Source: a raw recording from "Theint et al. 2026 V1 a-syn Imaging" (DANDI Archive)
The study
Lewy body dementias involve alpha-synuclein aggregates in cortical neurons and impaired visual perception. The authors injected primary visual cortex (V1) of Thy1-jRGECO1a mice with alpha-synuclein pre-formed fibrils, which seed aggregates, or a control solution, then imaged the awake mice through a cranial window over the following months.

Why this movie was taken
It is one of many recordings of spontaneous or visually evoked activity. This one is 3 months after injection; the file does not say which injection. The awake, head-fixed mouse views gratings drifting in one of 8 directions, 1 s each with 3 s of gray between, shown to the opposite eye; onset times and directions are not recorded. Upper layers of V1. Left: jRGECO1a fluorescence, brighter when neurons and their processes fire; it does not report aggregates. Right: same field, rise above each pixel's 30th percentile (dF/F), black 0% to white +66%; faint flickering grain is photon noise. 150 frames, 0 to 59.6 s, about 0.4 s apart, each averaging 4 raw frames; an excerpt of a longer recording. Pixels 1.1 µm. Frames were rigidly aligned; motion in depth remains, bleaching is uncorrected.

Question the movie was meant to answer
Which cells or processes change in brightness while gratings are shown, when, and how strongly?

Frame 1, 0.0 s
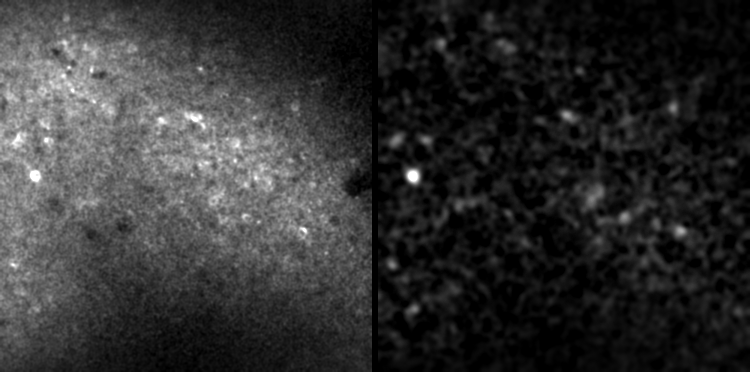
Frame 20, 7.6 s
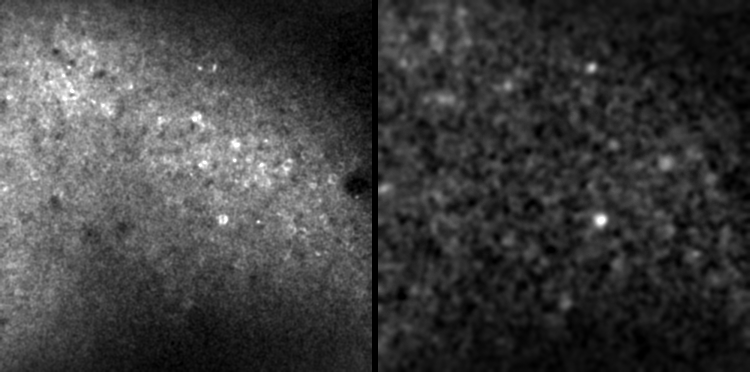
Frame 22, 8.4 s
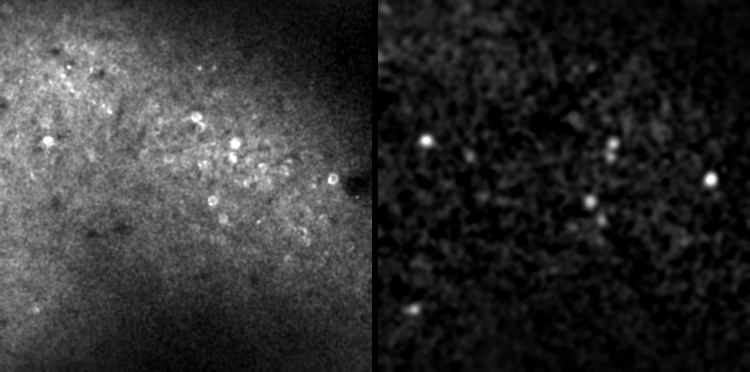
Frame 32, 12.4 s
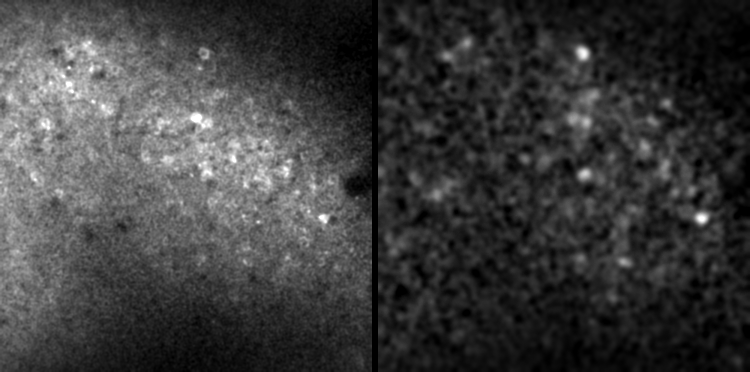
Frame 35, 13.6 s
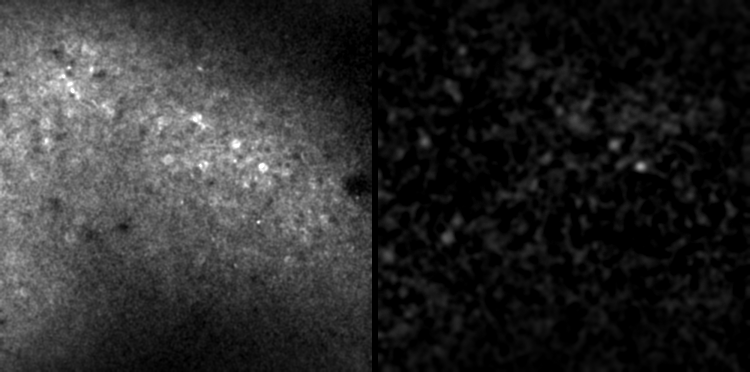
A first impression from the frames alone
One neuron fires in doublets about 4 s apart that recur every 16 s; with the trio, this hints at a fixed 8-grating (32 s) order that was not recorded. Seen: the far-edge soma is bright at 0.0 and 3.6 s, at 31.6-32.4 and 35.6 s, and at 47.6 and 51.6 s. It is weakly raised at 15.2 s, and the notes list a 'distant neuron' at 16.0 and 19.6-20.0 s that may be the same cell. That makes doublets starting near 0, (16), 32 and 48 s. The early trio leads at 7.6 and (two members) 39.6 s, and at 27.6 and 59.2-59.6 s, so each event returns 32 s later. Counting gratings, the far-edge cell occupies positions 0 and 1 modulo 4, and the full trio occupies 2 and 3. Established: eight directions make four orientations, and 8 x 4 s = 32 s. Inference: the order may be fixed and cyclic, with opposite directions 16 s apart, and the far-edge cell may be tuned to two neighbouring orientations. The notes report multiples of 4 s but not this higher-order period, which might recover missing stimulus information. Against it: the far-edge cell is weakly raised at 24.4 s, the near-gap trio member also fires at 43.2, 51.6 and 56.0 s, and the cells below the gap and near the upper edge active at 12.4 s are not clearly back at 44.4 s. The slots were found after the fact in one minute.

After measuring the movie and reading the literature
V1 response pattern repeats every eight gratings
In 4 of 4 grating recordings, and in 0 of 2 recordings without gratings, the pattern of active visual-cortex neurons tends to return after 32 seconds, as it would if the eight gratings were shown in one repeating order; the proposed 16-second repeat, based on one neuron, is weak.

What could not be tested comes first. There is no stimulus log, the source paper could not be opened, and each clip covers less than two 32 s cycles. That the recurrence below is grating direction is inferred.

The reader saw one neuron fire in pairs about 4 s apart, returning every 16 s, and guessed that the grating order was fixed and 32 s long. The two parts fare differently.

The cell is real, and 3 of its 4 claimed pairs are clear: 59 and 37% at 0 and 3.6 s, 54 and 48% at 32 and 35.6 s, 42 and 41% at 47.6 and 51.6 s. The pair at 15.6 and 19.6 s is the same cell at only 25 and 21%, while a 38% event at 24.4 s falls outside the scheme. Its responses correlate 0.70 eight gratings apart and 0.04 four apart. The 16 s rhythm is weak and was chosen after the fact.

The 32 s idea was tested on whole populations, and on movies the reader had not used. In 4 of 4 grating movies, from three mice, population patterns are most alike at exactly 32.0 s among delays of 12 to 44 s (familywise p 0.009 or less); in 0 of 2 spontaneous movies, one from the same mouse, is that so. In the main movie the peak stays at 32.0 s without the four named cells (p=0.019). Of 25 pairs of gratings 32 s apart, 21 are positively correlated, and 23 of 50 best matches lie eight gratings away, about four by chance. The match is strongest around the response and vanishes between responses. Frame averaging and alignment cannot easily make this, since the spontaneous clips were processed the same way.

Some measurements went against it. The main movie is weak by trial: 1 of 12 best matches, 68 of 200 random halves significant, and pixel grid p=0.062. Lag 10 was as strong there in one analysis. Many cells do not recur. One half of a spontaneous movie passed by chance, though only 11 of 200 halves did.

The simplest reading is a fixed cycle of eight gratings. Reshuffling within blocks of eight fits poorly in two movies, but is not excluded in the main movie.

The claim that opposite directions sit 16 s apart is not supported for this mouse, although mouse 285 shows it. In mouse 969 similarity is higher three positions apart, clearly only at 4 months; this was not predicted.

Cycling gratings in order is established practice (PMC8397766). What is new is only that these unlabelled recordings appear to do so: useful for pooling trials, with no bearing on synuclein pathology.

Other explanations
1. Directions reshuffled within each block of eight. About 10%. About 1 in 8 lag-8 pairs would match. A rough simulation gives p=0.0002 and 0.003 in mice 284 and 285, 0.043 in the 4-month movie and 0.059 in the main movie. So disfavoured in 2 of 4 movies, marginal in the 4-month movie, and not excluded in the main one.

2. Slow internal or arousal rhythm. About 3%. Against: the same 32.0 s in four movies from three mice, tied to response phase, absent in 2 of 2 spontaneous movies.

3. Drift, bleaching, frame averaging, alignment or excerpting. About 1%. Averaging 4 frames blurs 0.4 s and cannot make a 32 s repeat; all six clips got the same processing and the two spontaneous ones show none; no duplicate frames. Excerpting does limit the data to under two cycles, so chance has more room.

4. Far cell's 16 s doublets: a cell driven at two positions in the 32 s cycle plus trial variability. About 65%. For: weak at 15.6/19.6 s, 38% at 24.4 s, lag-4 r=0.04.

5. Far cell tuned to two neighbouring orientations, opposites 16 s apart. About 25%. For: mean peak 41% at positions 0 and 1 modulo 4 against 17% elsewhere, period-4 grouping p=0.033. Against: post hoc; no population 16 s recurrence in this mouse.

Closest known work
Nearest: PMC8397766 (opened at passages). Mouse V1 two-photon imaging with 8 repeats of 12 grating directions 'presented in order', 2 s on and 4 s gray. Same: gratings cycled in a fixed order. Different: order known, GCaMP6s, no synuclein. Left as new: only that these four recordings, which carry no stimulus log, behave as if the order was cyclic.

PMC9981605 (opened at passages): random versus rotating grating sequences in V1; order affects response gain. Much faster (4 Hz, no gap), order known.

PMC10849505 (opened at passages): learned fast grating sequences in mouse V1, order known.

PMC6181368 (opened at passages): Thy1-jRGECO1a V1 neurons tuned to 8 grating directions; the passages read do not give the order.

PMC8643497 (abstract opening only, not opened): cortical dysfunction after alpha-synuclein seeding; nothing on stimulus order in what was seen.

Searches that found no recovery of this dataset's order: checks.

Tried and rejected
- 16 s population recurrence: absent in both mouse 969 grating movies; lag 4 passed p<0.05 in 2 and 0 of 200 halves there, 35 in mouse 284 and 158 in mouse 285.
- Opposites four positions apart as a general rule: supported only in mouse 285.
- One order shared across movies: no common shift (r up to 0.53), undecided.
- Same cells across months in mouse 969: fields could not be registered.
- Duplicate or spliced frames: none.
- 4 s locking from onsets alone: r 0.16, 0.25, 0.08 and 0.16 in grating movies, but a spontaneous movie gives 0.26, so not relied on.
- False positives of my own measures: in the spontaneous movie of mouse 123 one half gave lag-8 p=0.014 with 6 of 14 best matches, and its grid lag 4 p=0.017. Over 200 halves that movie passes lag 8 in 11, about the nominal 5%.
- Other raised lags: lag 10 in the main movie (p=0.014), lags 5 (p=0.011) and 11 (p=0.037) in the 4-month movie, lag 7 (p=0.015) in mouse 969's spontaneous movie.

